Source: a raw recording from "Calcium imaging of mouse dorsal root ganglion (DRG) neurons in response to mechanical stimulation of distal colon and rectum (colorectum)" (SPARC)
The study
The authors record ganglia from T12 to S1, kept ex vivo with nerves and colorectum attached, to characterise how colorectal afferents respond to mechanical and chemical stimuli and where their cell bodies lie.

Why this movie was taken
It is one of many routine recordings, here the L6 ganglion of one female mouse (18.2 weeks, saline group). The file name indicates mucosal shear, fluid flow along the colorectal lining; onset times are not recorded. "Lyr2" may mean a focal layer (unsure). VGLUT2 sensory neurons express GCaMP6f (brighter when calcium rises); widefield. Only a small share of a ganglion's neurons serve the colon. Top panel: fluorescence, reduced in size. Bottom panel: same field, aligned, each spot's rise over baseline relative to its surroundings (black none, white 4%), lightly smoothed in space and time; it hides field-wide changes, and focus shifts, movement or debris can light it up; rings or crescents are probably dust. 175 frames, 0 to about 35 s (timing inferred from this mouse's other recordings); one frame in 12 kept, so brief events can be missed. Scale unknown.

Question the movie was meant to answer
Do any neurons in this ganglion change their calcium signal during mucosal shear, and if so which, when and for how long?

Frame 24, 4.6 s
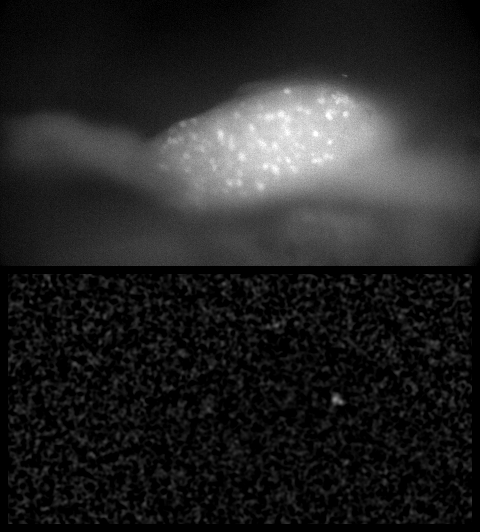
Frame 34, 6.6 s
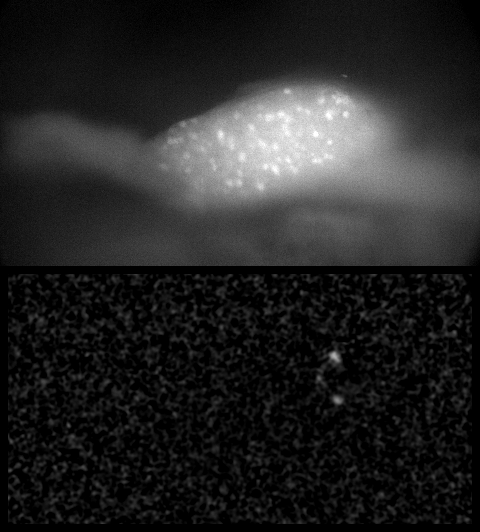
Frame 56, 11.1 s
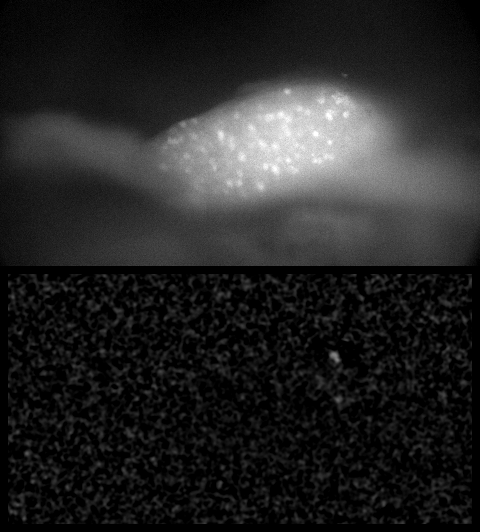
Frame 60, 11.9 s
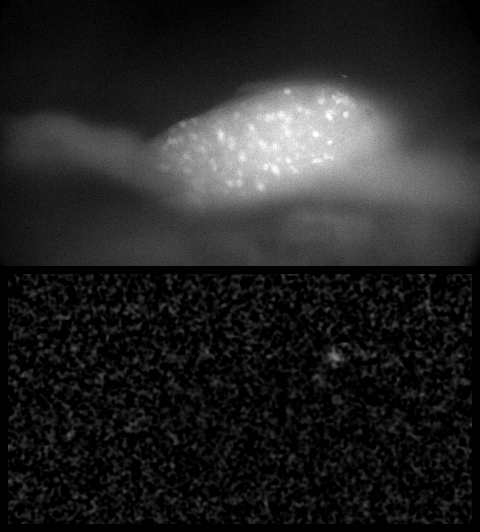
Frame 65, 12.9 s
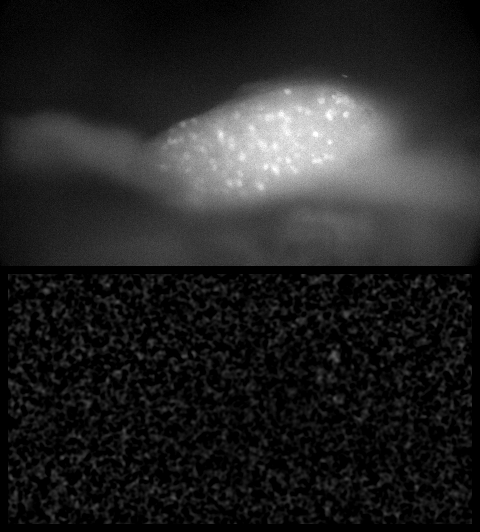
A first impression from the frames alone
Onset-locked, adapting calcium response: best candidate for a shear-responsive L6 neuron. Seen: the site is quiet at 4.6 s, rises from about 4.8-5.0 s, is strongest at 7-8 s (nearly 3%), and fades into the grain by about 16 s without moving. The rise starts a few tenths of a second after a small ganglion nudge at 4.6 s. The notes find the same nudge in two other shear recordings. The opposite nudge at about 26.6 s does not reproduce this response, so displacement alone is a poor explanation. Inference: flow recruits the neuron, which then adapts while flow continues.

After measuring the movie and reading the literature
Gut-stimulus-driven nerve cell that fades in one trial
In this recording one spot in an L6 ganglion, probably a nerve cell, brightens about half a second after the tissue nudge that probably marks flow starting in the colon and fades within ten seconds, but the same spot also brightens when the colon is inflated and only faded like this in one of three flow recordings.

What could not be tested comes first: valve times, luminal pressure during flow, and a repeat shear trial at this focus are all missing. So neither shear as the cause nor adaptation as the mechanism is shown.

The event itself is real. At the dim upper-left edge of the bright cluster, fluorescence relative to a local ring rises to 4-5% by about 6.2 s, peaks at 7.4 s, halves by 13 s and is nearly gone by 16 s, with a small second rise at 20 s. Noise is 0.63% per frame; elsewhere in the ganglion the same measure never exceeds 1.05%. It is the largest step in the site's trace.

Movement predicts at most 1.1%, and 0.1% at the peak; a 2-px blur predicts 1.5%. The opposite nudge gives nothing. Only the first 0.5% or so at 4.8-5.2 s could be motion, so the secure onset is 5.2-5.4 s. I measured the raw panel, so the display's smoothing did not create it. Keeping one frame in 12 can hide brief spikes but cannot create a rise sustained over some 50 frames. Widefield blur does mean that two cells could be merged.

The other movies change the reading. The site rises in 3 of 3 distension recordings and 2 of 3 shear recordings, as its own peak: control discs equally far from the bright neighbour B pick up almost none of B's light. It is therefore not a shear-only source. By the authors' scheme a cell driven by both stimuli is muscular-mucosal, 18.4% of their L6 sample, but flow may also stretch the colon.

Adaptation rests on 1 of 3 shear recordings. All three share nudges at about 4.7 and 26.6 s, and B holds a plateau between them in Lyr1, so flow probably lasted about 22 s and A faded during it here. Against this, A climbs through Lyr1 shear and is silent in Lyr3 shear, where the same focal layer still shows it weakly in distension. Across distension steps it falls in one recording, grows in one and is flat in one.

Shear response does vary between recordings, in A (2 of 3) and in B (1 of 3 sustained), while distension drives both in 3 of 3. Weaker flow, focus or trial order could each explain that.

PMC6513768, the nearest paper I opened, already describes shear- and distension-driven L6 cells, and adaptation of colorectal afferents is known. What is left as new is one site's time course in one mouse. The first reader saw a real onset-locked response; its shear specificity is not supported and its adaptation is a single-trial inference.

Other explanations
1. Motion artefact (about 0.02). Predicted 1.1% at most uncorrected and 0.1% in the 7-10 s window, against 4.2% measured; correlation with y shift over 4.6-16 s is -0.03 (but 0.48 in Lyr2 distension, where stimulus and movement coincide); no rise at the opposite nudge. It could explain the first 0.5% at 4.8-5.2 s.
2. Focus change or debris (about 0.03). A 2-px blur gives only +1.5%. The focus index does fall 3-4%, but stays low when the signal has gone; nothing else changes by more than 1.05%.
3. Pressure or stretch from flow, not shear (about 0.4; compatible with the kept claim). For: 3 of 3 distension recordings activate the site; onset nudges are about 0.45, 0.2 and 0.14 px in Lyr1, Lyr2, Lyr3 shear, and Lyr3, the weakest, gives no response. Against: A's early response is larger in Lyr2 than Lyr1 shear, and neighbour B, strongly distension-sensitive at this focus, gives at most a brief 3% rise in the main movie.
4. The stimulus itself faded (about 0.3). The nudge decays by 7-10 s, before the signal; flow was not logged.
5. Spontaneous activity coinciding with onset (about 0.15). For: a second bump at 20 s, silence in Lyr3 shear, a neighbouring site drifting independently. Against: the single largest event of the trace is at onset and onset matches recur in Lyr1 shear and Lyr2 distension.
6. Glow from neighbour B in the other movies: tested and rejected; equidistant controls get 0-7% of B in the four other movies where B is active, the site 25-73%, with its own peak in the profiles.
7. Two overlapping cells (about 0.2). Elongated footprint, but both halves share one time course.

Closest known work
Nearest: PMC6513768 (opened): 791 colorectal afferents, 718 in L6; L6 has 29% mucosal and 18.4% muscular-mucosal cells; Fig. 3C caption describes a typical shear trace. Same: preparation, ganglion, reporter, stimuli, class. Differs: in the passages read, no within-flow decay or trial-to-trial comparison. Left as new: only one site's time course in one mouse.
PMC7991386 (opened): same method and classes; says shear-evoked spikes are usually below 2 Hz. Differs: male mice, no adaptation found in the passages read.
PMC6288476 (review, passages opened): muscular/mucosal afferents are pelvic-only in mouse, about 25% of mechanosensitive pelvic fibres; pelvic muscular afferents adapt more slowly to maintained distension than splanchnic ones. Same: class, and adaptation as a known property. Differs: not soma imaging, not flow.
PMC3791392 (not opened; abstract opening only): recordings of stretch-activated firing at mouse colon endings.

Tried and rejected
My own earlier worry that B's glow explains the site's rises in other movies: rejected by equidistant controls and line profiles; glow from C in Lyr3 distension was not controlled. Single-exponential fit of the decay: no meaningful constant (tau 54 s with a large negative offset), not used. Splitting A into two cells: no difference in time course. The "mid" site (319,113) rises about 1% and follows displacement in distension movies, so it was not treated as a neuron. The S1 and L1 distension movies were not opened because the five-movie limit went to this ganglion.

